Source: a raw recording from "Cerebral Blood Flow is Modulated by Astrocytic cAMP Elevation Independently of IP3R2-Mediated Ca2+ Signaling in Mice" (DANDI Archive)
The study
Astrocytes wrap the brain's blood vessels. The authors ask whether a rise in astrocyte cAMP changes vessel diameter, and whether that needs calcium release through the IP3 receptor type 2 (IP3R2). bPAC, a bacterial enzyme that makes cAMP under blue light, is expressed in mouse cortical astrocytes by AAV.

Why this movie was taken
It is one of many recordings from IP3R2 wild-type and knockout mice given the same pulse; it was not chosen for its content. This is an awake, 18-week-old male wild-type mouse; somatosensory cortex is seen from above with a one-photon macroscope. Astrocytes carry Pink Flamindo (brighter when cAMP rises); vessels are dark and single cells are not resolved. Left: fluorescence. Right: smoothed change from the first 18 s (mid-grey none, white brighter, black dimmer, ±13.8%). Blue light is on from 18.9 to 19.9 s; the even flash then is light leaking into the camera. The clip covers 0 to 119.2 s in 150 frames, 0.8 s apart, each averaging 4 raw frames, from a longer recording. Motion and bleaching are uncorrected; blood volume, movement and bleaching also alter brightness. Scale not recorded.

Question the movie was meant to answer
Does brightness over the cortex and its vessels change after the blue-light pulse, and if so where, when and in which direction?

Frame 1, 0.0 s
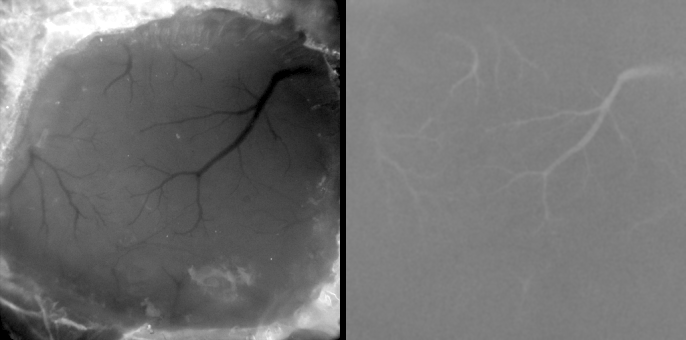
Astrocytes here fill the cortex and wrap its vessels with endfeet, where their signals can reach the smooth muscle and pericytes that set vessel tone. When neurons become active, arterioles normally dilate and supply more blood; how much astrocytes contribute, and through which messenger, is debated. The blue pulse will make bPAC convert ATP to cAMP inside astrocytes, bypassing their receptors, and Pink Flamindo should brighten if cAMP rises. This wild-type mouse retains IP3R2, so calcium release from astrocyte stores remains available downstream.

No pulse has been given yet, so this is a resting, awake cortex. Branching surface vessels stand out because haemoglobin absorbs light; whether the large tree is arterial or venous cannot be settled from this frame. The tissue between vessels sits close to its 18 s average, so astrocyte cAMP shows no obvious departure from rest. The vessels, however, are slightly brighter than their own average along nearly the whole tree. They probably hold a little less blood now than they will over the following seconds, as spontaneous vasomotion or arousal changes in an awake mouse could produce. Brightening across the trunk's full width, without paired bright and dark edges, argues against simple sideways movement. Vascular signal therefore fluctuates before any stimulation.

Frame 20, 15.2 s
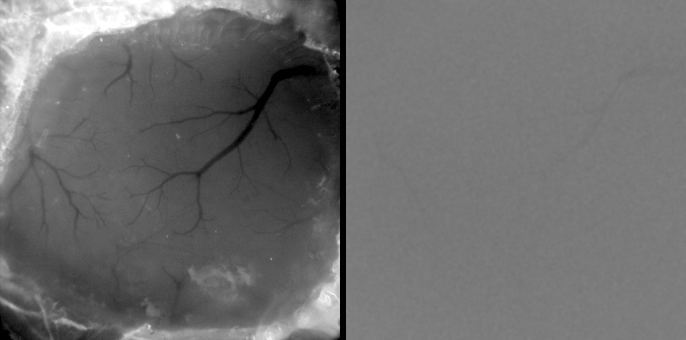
The cortex settles into a quiet resting state, with only small vascular fluctuations before the pulse. The vessels lose most of their initial brightness within about 2.4 s and are slightly darker than their average by 4.8 s, as expected if they refilled with a little absorbing blood. This supports the earlier reading of low vascular blood content at the start. A brief constriction that relaxed, perhaps linked to arousal or movement, is one possible cause, but diameter cannot be read from these frames. Afterwards the main trunk only wavers faintly around its average, too weakly to count as a separate event.

The tissue between vessels shows no localised brightening, so there is no sign of a spontaneous astrocyte cAMP rise. By 15.2 s it is very slightly and evenly dimmer, which bleaching or a small rise in tissue blood volume could explain without any fall in cAMP. Any response to the pulse will have to exceed these vascular fluctuations and this slight dimming.

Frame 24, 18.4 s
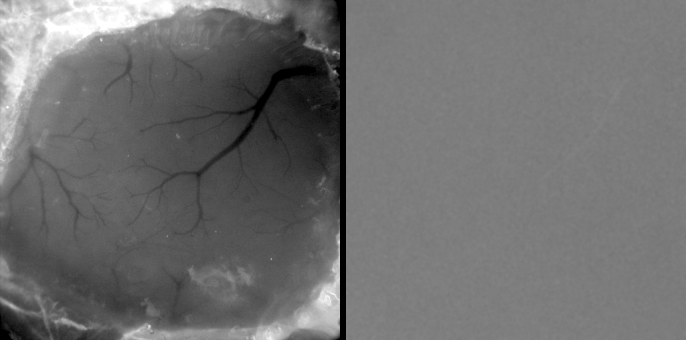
The cortex stays at rest to the last moment before the blue pulse, with no new vascular event. The main trunk is faintly darker than its average at 15.2 s, close to average by 16.8 s, faintly darker again at 17.6 s and faintly brighter at 18.4 s. This reversal between neighbouring frames is too weak and irregular to count as dilation or constriction. Small brain movements may contribute, since at 17.6 s the trunk has a thin bright edge beside its darker part; small changes in blood content could add to it.

The tissue shows no localised Pink Flamindo rise, so there is no sign that astrocyte cAMP is climbing before bPAC is activated. The even dimming noted at 15.2 s eases, returns at 17.6 s and eases again, a reversible flicker of about half a percent. It rides on a slow decline of roughly 0.05% per second across most of the cortex since the start, which parts of the non-cortical rim share. Bleaching or fading illumination explains that shared decline better than falling cAMP. The pulse therefore meets a quiet but slowly dimming baseline.

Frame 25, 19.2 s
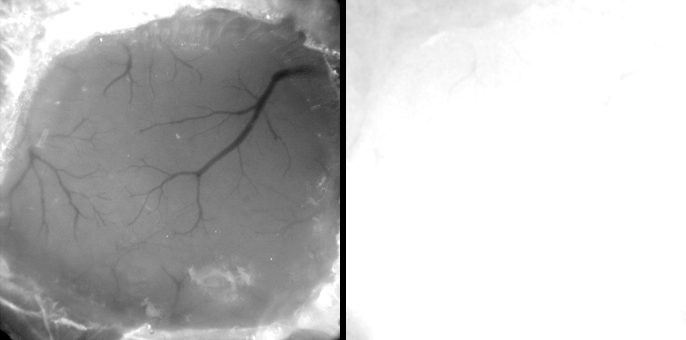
Blue light is now reaching the astrocytes, so bPAC should be switching on: its flavin-binding BLUF domain absorbs the light and activates the attached cyclase, which makes cAMP from ATP. In other work, this enzyme turns on quickly and stays active for some seconds after the light ends, so cAMP should build up beyond the one-second pulse.

None of that can be read yet. Tissue, vessels and the non-cortical rim all brighten within one 0.8 s frame, and the change signal exceeds its upper limit over nearly the whole cortex, as expected from blue light leaking into the camera. A Pink Flamindo rise hidden beneath it can be neither shown nor excluded. The paler vessels likewise do not show constriction, because added light lifts dark vessels too. The vascular tree keeps its position and branching, with no gross movement or obvious calibre change. The first useful test of cAMP or vessel tone comes after the light goes off.

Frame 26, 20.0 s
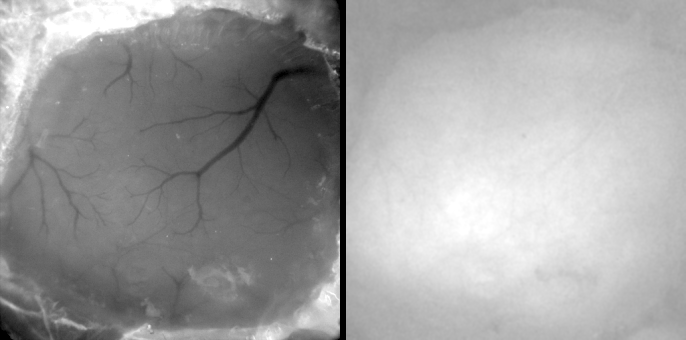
Astrocytes have just come out of the blue pulse, and bPAC is probably making cAMP now; in neurons its effect takes about 10 s to fall by half after a brief flash (PMC8522238). The non-cortical rim loses most of its added brightness within 0.8 s, as leaked light should, but the cortex does not. About half of the added brightness remains across much of the cortex, and about three quarters remains between the left and central vessel trees, where the signal is about 13% above baseline.

An early Pink Flamindo rise in astrocytes with more bPAC or more blue light could produce this. So could leaked light from the pulse's last moments, still averaged into this frame. A brief blue-light effect on the sensor itself is possible, as in related mApple-based red sensors, but Pink Flamindo alone brightened little under blue light in cultured cells (PMC5544736). Persistence after the pulse will help separate these.

The vessels show no clear response: the large trunk nearly matches surrounding tissue, with only faint edge lines suggesting slight movement, and no dilation or constriction is evident yet.

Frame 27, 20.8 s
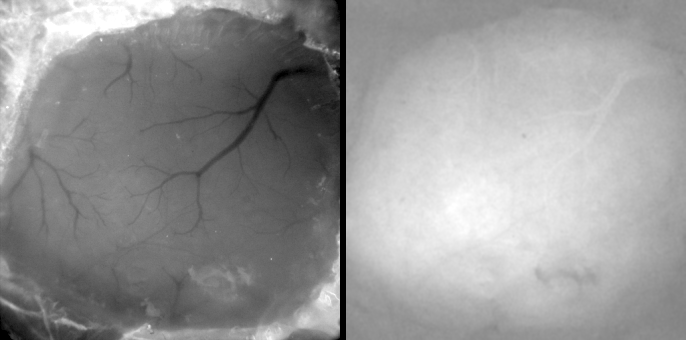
The astrocytes keep a raised Pink Flamindo signal after the blue light has ended, most clearly in cortex between the left and central vessel trees. The non-cortical rim has fallen almost to baseline and the excess has shrunk toward the right and lower margins, so leaked light no longer explains what remains. An early cAMP rise is now more likely, although a brief blue-light effect on the sensor could also decay this way. The pale patch in the lower cortex lags behind its surroundings, probably because it is opaque tissue with little sensor.

The large vessel trunk and its upper branches, near neutral at 20.0 s, now brighten more than nearby tissue. Sensor fluorescence scattered over a vessel should not raise its fractional signal above the tissue's, so these vessels may be losing absorbing blood, as in early constriction. Arousal by the flash or slight movement could also do this, and similar vessel brightening occurred at rest, so it must persist to count as a response.

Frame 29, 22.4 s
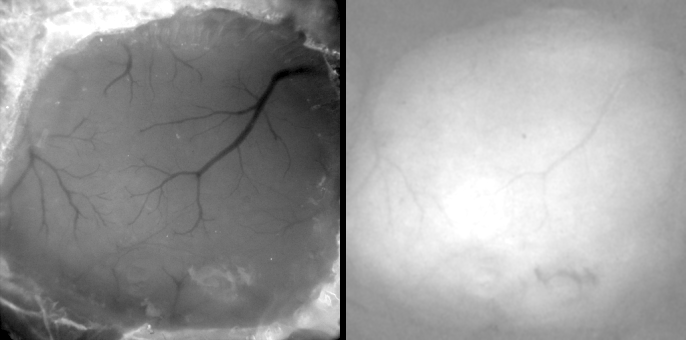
The astrocytes are probably still accumulating cAMP: Pink Flamindo signal climbs by about one percentage point over most of the cortex at 21.6 s, nearly 2 s after the light ended, and then holds at 22.4 s with little further gain. The non-cortical rim does not rise with it. Leaked light cannot grow after the pulse, and a brief blue-light effect on the sensor should fade, so continued bPAC activity fits better, although a fall in tissue blood volume could add to a step this small. The strongest focus, between the left and central vessel trees, reaches about 14% above baseline, perhaps because bPAC expression or light was greatest there.

The vessels reverse direction. The excess noted at 20.8 s fades first in the lower trunk and later in the upper trunk, while the left tree is already darker than nearby tissue at 21.6 s. By 22.4 s the lower central tree has joined it, though both remain above their own baseline. Refilling with blood or early dilation could do this, but vessels may simply lag because they contain no sensor. Calibre does not visibly change.

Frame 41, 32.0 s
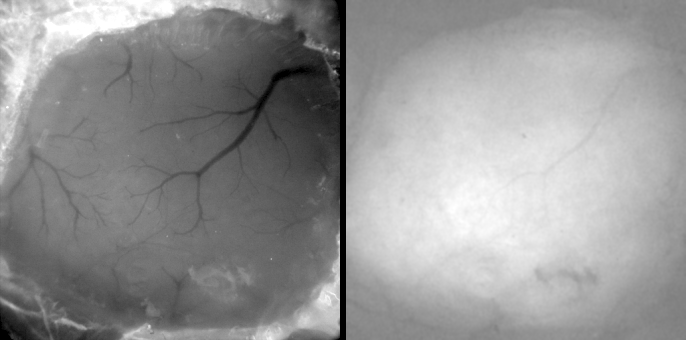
The astrocytes probably hold cAMP high for several seconds after bPAC activation, with synthesis roughly balanced by phosphodiesterase breakdown. Pink Flamindo signal stays raised across the cortex, and its focus between the left and central vessel trees is brightest, at about 14.5% above baseline, around 25.6 to 27.2 s. It dips at 28.8 s, recovers at 30.4 s and falls by 32.0 s. Such reversals within about 1.6 s are unlikely to be cAMP itself, so a true decline in cAMP cannot yet be claimed.

The vessels give their clearest darkening at 23.2 s, when the central trunk and its branches stand out about 10 to 18% more strongly against the tissue than before the pulse, roughly twice the strongest resting swing. The left tree does this slightly earlier. Most of the change fades by about 25 s, although tissue stays just as bright, so lack of sensor over vessels cannot be the whole cause. A transient gain in absorbing blood fits, possibly a brief dilation. The lower trunk and branches widen by no more than about 2%, however, so dilation is not shown. Its cause is also open: blue light alone dilates surface arterioles in mice without light-sensitive proteins (PMC5290324). Weaker darkening recurs at 28.8 and 32.0 s as tissue dims, as fluctuating blood volume would produce.

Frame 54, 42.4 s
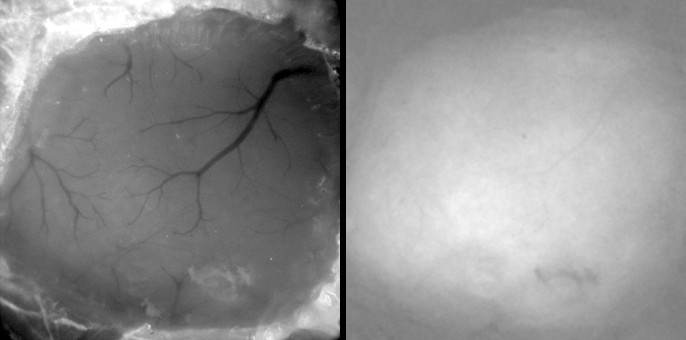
The astrocytes now appear to be past their cAMP peak, probably because bPAC has relaxed to its dark state and phosphodiesterases are breaking down cAMP faster than it is made. Pink Flamindo signal rebounds at 33.6 s, reaching the display limit again in the focus between the left and central vessel trees, then falls by 35.2 s and drifts lower to 42.4 s. It remains well above baseline across the cortex, so clearance is slow and incomplete. The focus fades in place without spreading, as expected if each region's cAMP follows its own synthesis and breakdown.

The trunk blends into the tissue from 36.8 to 40.8 s although the tissue is dimmer than at 33.6 s, so the link between trunk contrast and tissue brightness noted at 32.0 s does not always hold. This favours a real sensor decline, with bleaching a possible contributor. At 42.4 s the trunk again darkens slightly relative to tissue, probably another small blood-volume fluctuation; no sustained calibre change is evident.

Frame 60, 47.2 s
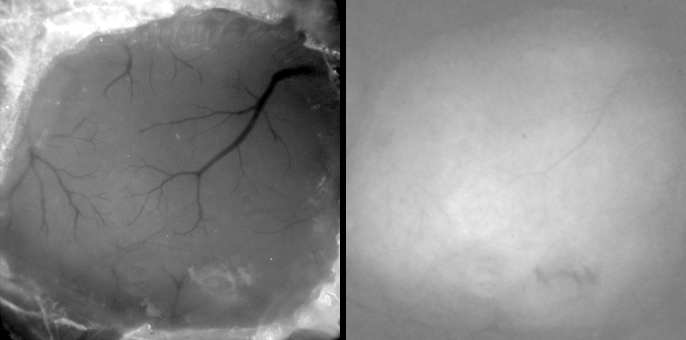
The astrocytes are probably still clearing cAMP slowly. Pink Flamindo signal in the focus between the left and central vessel trees wavers until about 44.0 s, then is modestly lower by 47.2 s. It fades in place and the surrounding cortex stays well above baseline, so more than 27 s after the pulse breakdown is far from complete; bleaching or rising tissue blood volume could contribute to this small decline.

The trunk darkening at 42.4 s is gone by 43.2 s, supporting a brief fluctuation. Faint dark lines appear on the left tree at 46.4 s, and by 47.2 s the trunk and fine branches of both trees are darker than nearby tissue, though still above baseline. Appearing in separate trees, this suggests slightly more absorbing blood, as early dilation or vasomotion would give. However, the trunk's line is narrower than the vessel, so a small shift or focus change could contribute. It must persist to count as a vascular response; calibre shows no clear change.

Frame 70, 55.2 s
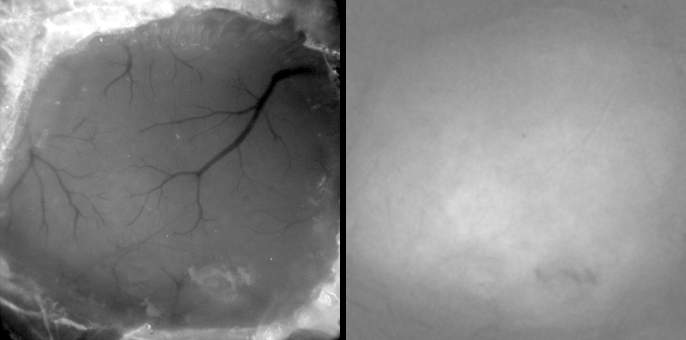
The astrocytes go on clearing cAMP, and the decline now exceeds the flicker between frames. Pink Flamindo signal is still high at 49.6 s, is lower by 52.8 s, recovers only partly at 53.6 s and is lower again at 55.2 s. The focus between the left and central vessel trees dims in place and stands out more as the upper cortex moves closer to baseline. By 55.2 s the focus keeps about 64% of its plateau signal but the upper cortex only about 41%. A lower starting level alone would not cause this if breakdown were simply proportional to cAMP. Phosphodiesterases or the sensor may be near saturation where cAMP was highest, or breakdown may be faster in the upper cortex; a shared slow dimming also exaggerates the loss of the weaker signal.

The vessels do not keep the darkening seen at 47.2 s, so it was not the start of sustained dilation. Instead the trunk brightens across its width at 49.6 s and again, more weakly, at 53.6 s, along with parts of other trees, and is near neutral in between and at 55.2 s. Brief falls in blood content, from vasomotion or arousal, probably explain this; no lasting calibre change is evident.

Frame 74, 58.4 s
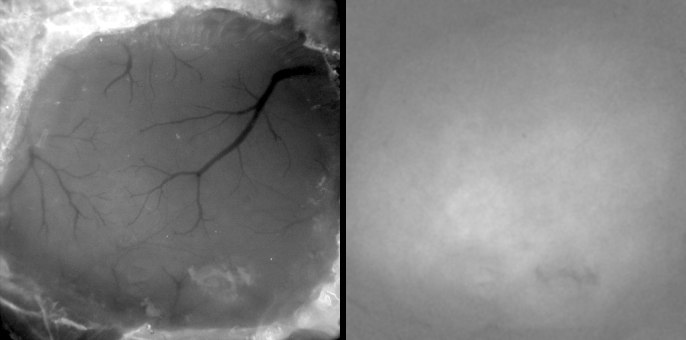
The astrocytes keep clearing cAMP slowly, nearly 40 s after bPAC was activated. Pink Flamindo signal slips slightly further between 55.2 and 58.4 s. The loss is clearest in the upper cortex, now close to baseline, while the focus between the left and central vessel trees stays raised and in place. The change is small and gradual, without the rebounds seen earlier, so it extends the decline rather than marking a new event. Phosphodiesterase breakdown remains the likeliest cause, but bleaching or a small rise in tissue blood volume could dim the cortex in the same way, and this recording cannot separate them.

The vessels stay quiet. The central trunk almost matches the surrounding tissue, with only thin, faint lines along it at 55.2, 56.0 and 58.4 s that nearly vanish in between. Lines along the vessel, rather than a change across its width, point to slight brain movement, not dilation or constriction. Falling cAMP is therefore accompanied by no visible vascular change over these 3 s.

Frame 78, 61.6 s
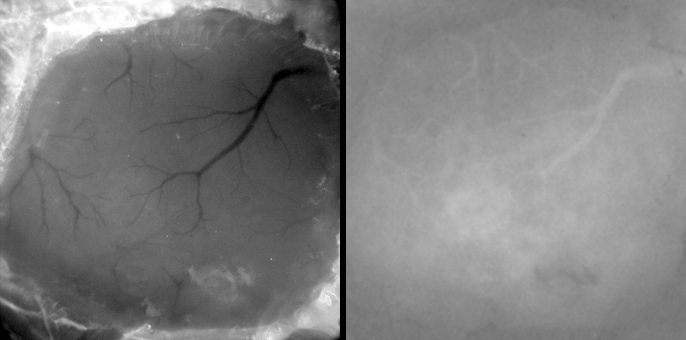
The vessels brighten abruptly, about 42 s after the pulse, while astrocyte cAMP is probably still falling slowly. At 60.0 s the trunk blends into the tissue. By 60.8 s both its edges have brightened, and by 61.6 s its whole width and branches of the separate trees stand out. The brightening follows the vessels' full width in every tree, the branches do not broaden, and fixed fine texture in the cortex stays about as sharp, so sideways movement or defocus does not explain it. A loss of absorbing blood fits, from constriction or from the brain pressing on its surface vessels. Stronger dark marks at the right rim suggest that the tissue there moves a little.

The lower cortex and the focus between the left and central trees dim together, mostly by 61.6 s. This is too sudden to be read as cAMP breakdown alone. A global loss of blood should brighten tissue, so blood may be shifting between surface vessels and deeper tissue, or haemoglobin oxygenation may be changing, perhaps with arousal. Similar vessel brightening occurred before stimulation, so a cAMP-driven response would need to persist. Branch calibre does not measurably change.

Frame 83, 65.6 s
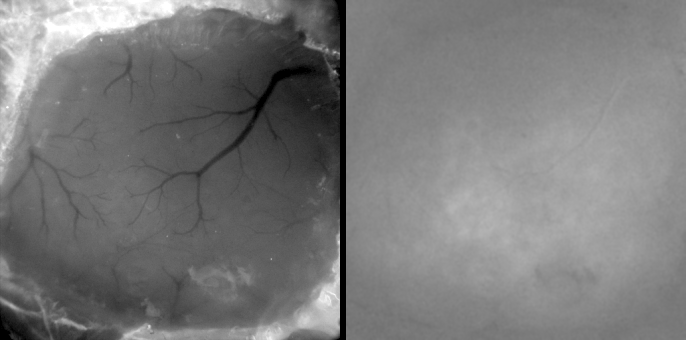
The vessels undergo a brief, reversible change, not a lasting constriction. Brightening across the central trunk and the separate trees peaks at 62.4 s, when vessel contrast is about 15 to 28% below rest, then fades over about 3 s, with the lower trunk returning before the upper trunk. By 65.6 s only a thin dark line beside a bright one remains, probably a slight shift in position. Cortex around the vessels also brightens at 62.4 s and then dims, so a transient fall and recovery in blood volume now fits better than the shift from vessels into tissue suggested at 61.6 s. Tissue outside the cortex brightens too, which favours a body-wide event such as arousal over a purely local one. Branches neither broaden nor consistently narrow, and fixed cortical texture stays sharp, so defocus is not the cause; vessels could instead hold less blood through a change in depth or through pressure on them.

The astrocytes' Pink Flamindo signal ends lower: the focus between the left and central trees is smaller and dimmer, and upper cortex is near baseline. Some of this is probably continued cAMP clearance, but the faster dimming tracks vessel refilling and should not be read as sudden cAMP loss.

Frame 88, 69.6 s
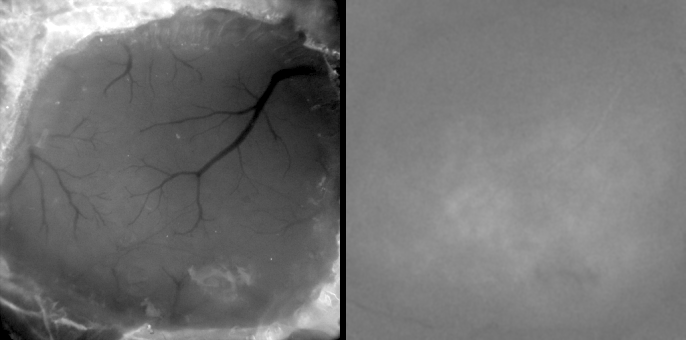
The astrocytes probably continue to clear cAMP, now about 50 s after the pulse. Pink Flamindo signal in the focus between the left and central trees is lower at 69.6 s than at 65.6 s but still above baseline, while the upper cortex is near baseline or slightly below it. The opaque patch in the lower cortex contrasts less with its surroundings, as expected if the sensor-bearing tissue around it is losing signal. Bleaching or rising blood volume could add to this.

The vessels make another brief excursion: the trunk and part of the left tree brighten at 67.2 s, mainly the upper trunk remains bright at 68.0 s, and it is near neutral by 68.8 s. This is weaker and shorter than the change at 62.4 s but again clears first from the lower trunk. Repetition every several seconds fits slow vasomotion or arousal better than a sustained cAMP-driven constriction, and fixed texture and vessel widths hold steady, so defocus is unlikely. The paired thin lines at 69.6 s suggest a small shift.

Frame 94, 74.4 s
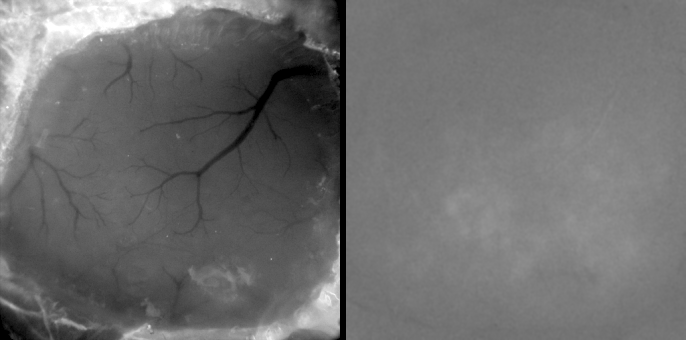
The astrocytes have now lost most of their Pink Flamindo signal, about 54 s after the pulse, probably as phosphodiesterases clear the remaining cAMP. The focus between the left and central trees changes little until 71.2 s, then fades in place to a weak, patchy remnant by 74.4 s, about 1% above baseline. A broader area below the central trunk is now equally raised, so the former focus no longer leads the cortex. Patchiness in the focus may reflect uneven bPAC or sensor expression, or fine vessels within it. The opaque lower patch again contrasts less with its surroundings, supporting sensor loss in tissue. The upper cortex is slightly below baseline and so is the non-cortical rim, which bleaching or fading illumination explains more simply than cAMP below its resting level. The same drift exaggerates the apparent clearance elsewhere.

The vessels brighten weakly once more: the upper trunk does so across its width at 72.8 s, but only thin lines remain at 73.6 and 74.4 s. Following the changes at 62.4 and 67.2 s, this fits small, recurring fluctuations in blood content, with slight movement contributing, and not a sustained change in calibre.

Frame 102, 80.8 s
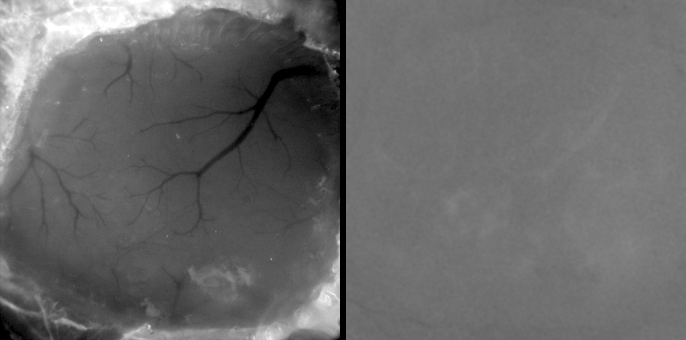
The astrocytes have cleared nearly all of the cAMP signal that can still be read, about 61 s after the pulse. Pink Flamindo signal in the focus between the left and central trees wavers until 76.8 s, then shrinks in place to a few faint spots by 80.8 s, while the opaque lower patch almost merges with its surroundings. A broader, fainter area below the central trunk remains raised as well. Phosphodiesterase breakdown probably accounts for much of the fall. Most of the cortex and the non-cortical rim now sit 1 to 2% below their pre-pulse level, so bleaching or fading illumination contributes, and crossing the baseline does not mark the end of the cAMP rise. The spots exceed nearby cortex by about 1%, and the broader area exceeds the rim by a little more, so some cAMP probably persists in both.

The vessels show two more weak brightenings of the trunk, at 76.0 to 76.8 s, together with part of the left tree, and at 80.8 s in the upper trunk. The first is gone from the trunk by 77.6 s, which again fits recurring vasomotion or arousal. Thin paired lines at 80.0 s suggest slight movement as well, and no lasting calibre change appears.

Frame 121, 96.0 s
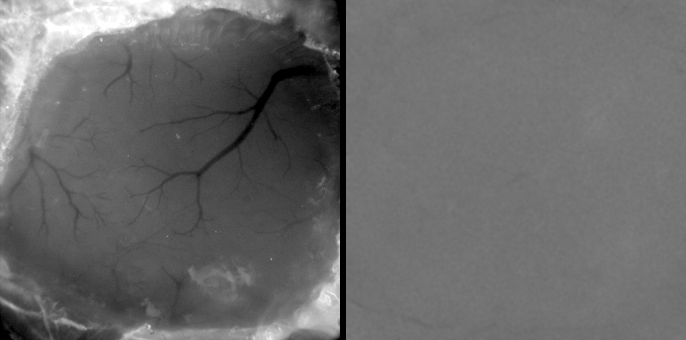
The astrocytes lose almost all of the last readable cAMP signal. Pink Flamindo's remaining spots between the left and central trees fade from 83.2 s; the brightest is about half as strong by 91.2 s and barely visible at 96.0 s. The broader area below the central trunk also outlasts most of the focus, remaining visible around 88 s. Phosphodiesterases have probably cleared most of the excess. The cortex is otherwise uniform but slightly below its pre-pulse level, and the non-cortical rim has fallen similarly, so bleaching or fading illumination leaves the exact recovery time uncertain.

The vessels brighten far more strongly around 85.6 s, in every tree, building from 84.0 s and nearly neutral by 88.0 s. At the peak, vessel contrast is about 20 to 30% below rest, yet branches are no wider or narrower than usual and fixed cortical texture stays sharp. Defocus strong enough to do this would broaden the branches and blunt that texture, and a uniform veil of stray light would brighten the tissue between vessels just as much. A brief loss of absorbing blood fits better, as arousal or pressure on the surface vessels could cause. Brightening of dark cortex beside the trunk's origin and of the upper rim shows that the event is not confined to vessels, and marks at the right rim suggest slight movement. No sustained vascular response follows through 96.0 s.

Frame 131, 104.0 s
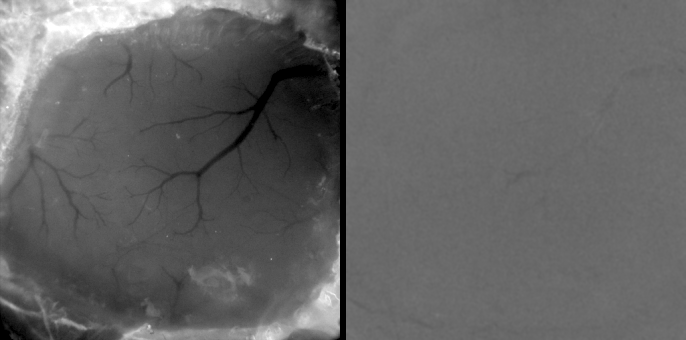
The vessels go through weak, reversible fluctuations, with no sign of a late response to cAMP. The trunk is faintly darker than tissue at 96.8 s. The left tree then brightens first, near its root at 97.6 s, while the central trunk is still almost neutral. The trunk joins by 98.4 s and is brightest at 99.2 to 100.0 s, with some side branches; it lapses almost to neutral at 100.8 s and brightens again at 101.6 to 102.4 s. Defocus or stray light should affect all vessels together, so this staggered onset fits brief local changes in blood content better, as vasomotion could cause; uneven movement of an awake brain remains possible. By 104.0 s the upper trunk and a lower branch are faintly darker than nearby tissue, suggesting slight refilling or a small shift. No calibre change is visible.

The astrocytes show no renewed Pink Flamindo signal, and the last faint spot of the focus merges with its surroundings near 99 s. The cortex is otherwise uniform and dims slightly further, mostly in one step at 96.8 s. The non-cortical rim dims as well, so bleaching or fading illumination explains this better than further cAMP clearance.

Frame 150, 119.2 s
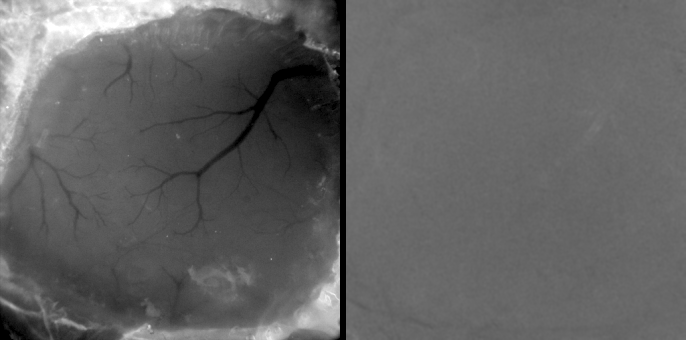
The astrocytes stay at their late, low-signal state almost 100 s after the pulse, with no second cAMP rise. Pink Flamindo signal is nearly uniform and continues to sink slowly, from about 2% to about 2.5% below its pre-pulse level since 104 s. Much of the non-cortical rim sinks as well, so this is probably progressive bleaching or fading illumination and not falling cAMP.

The vessels fluctuate weakly again. The central trunk and several other vessels brighten at 107.2 to 108.0 s. At 108.8 s a left-tree branch and a lower branch of the central tree are faintly darker while the upper trunk is still bright. The trunk brightens again at 112.0 s, eases at 112.8 s and returns more weakly by 114.4 s, with the left-tree root and upper vessels; most of this fades by 116.8 s, leaving mainly a faint stretch of mid-trunk at 119.2 s. Local vasomotion or slight tilt could explain opposite changes in different branches.

Over the clip, the tissue signal rose after the pulse and returned to its drifting baseline over about 70 to 80 s, consistent with cAMP synthesis and clearance. The vessels brightened briefly just after the pulse, darkened around 23 s and recovered within seconds; the later changes were recurrent fluctuations like those before it. Calibre stayed steady within a few percent in the branches.

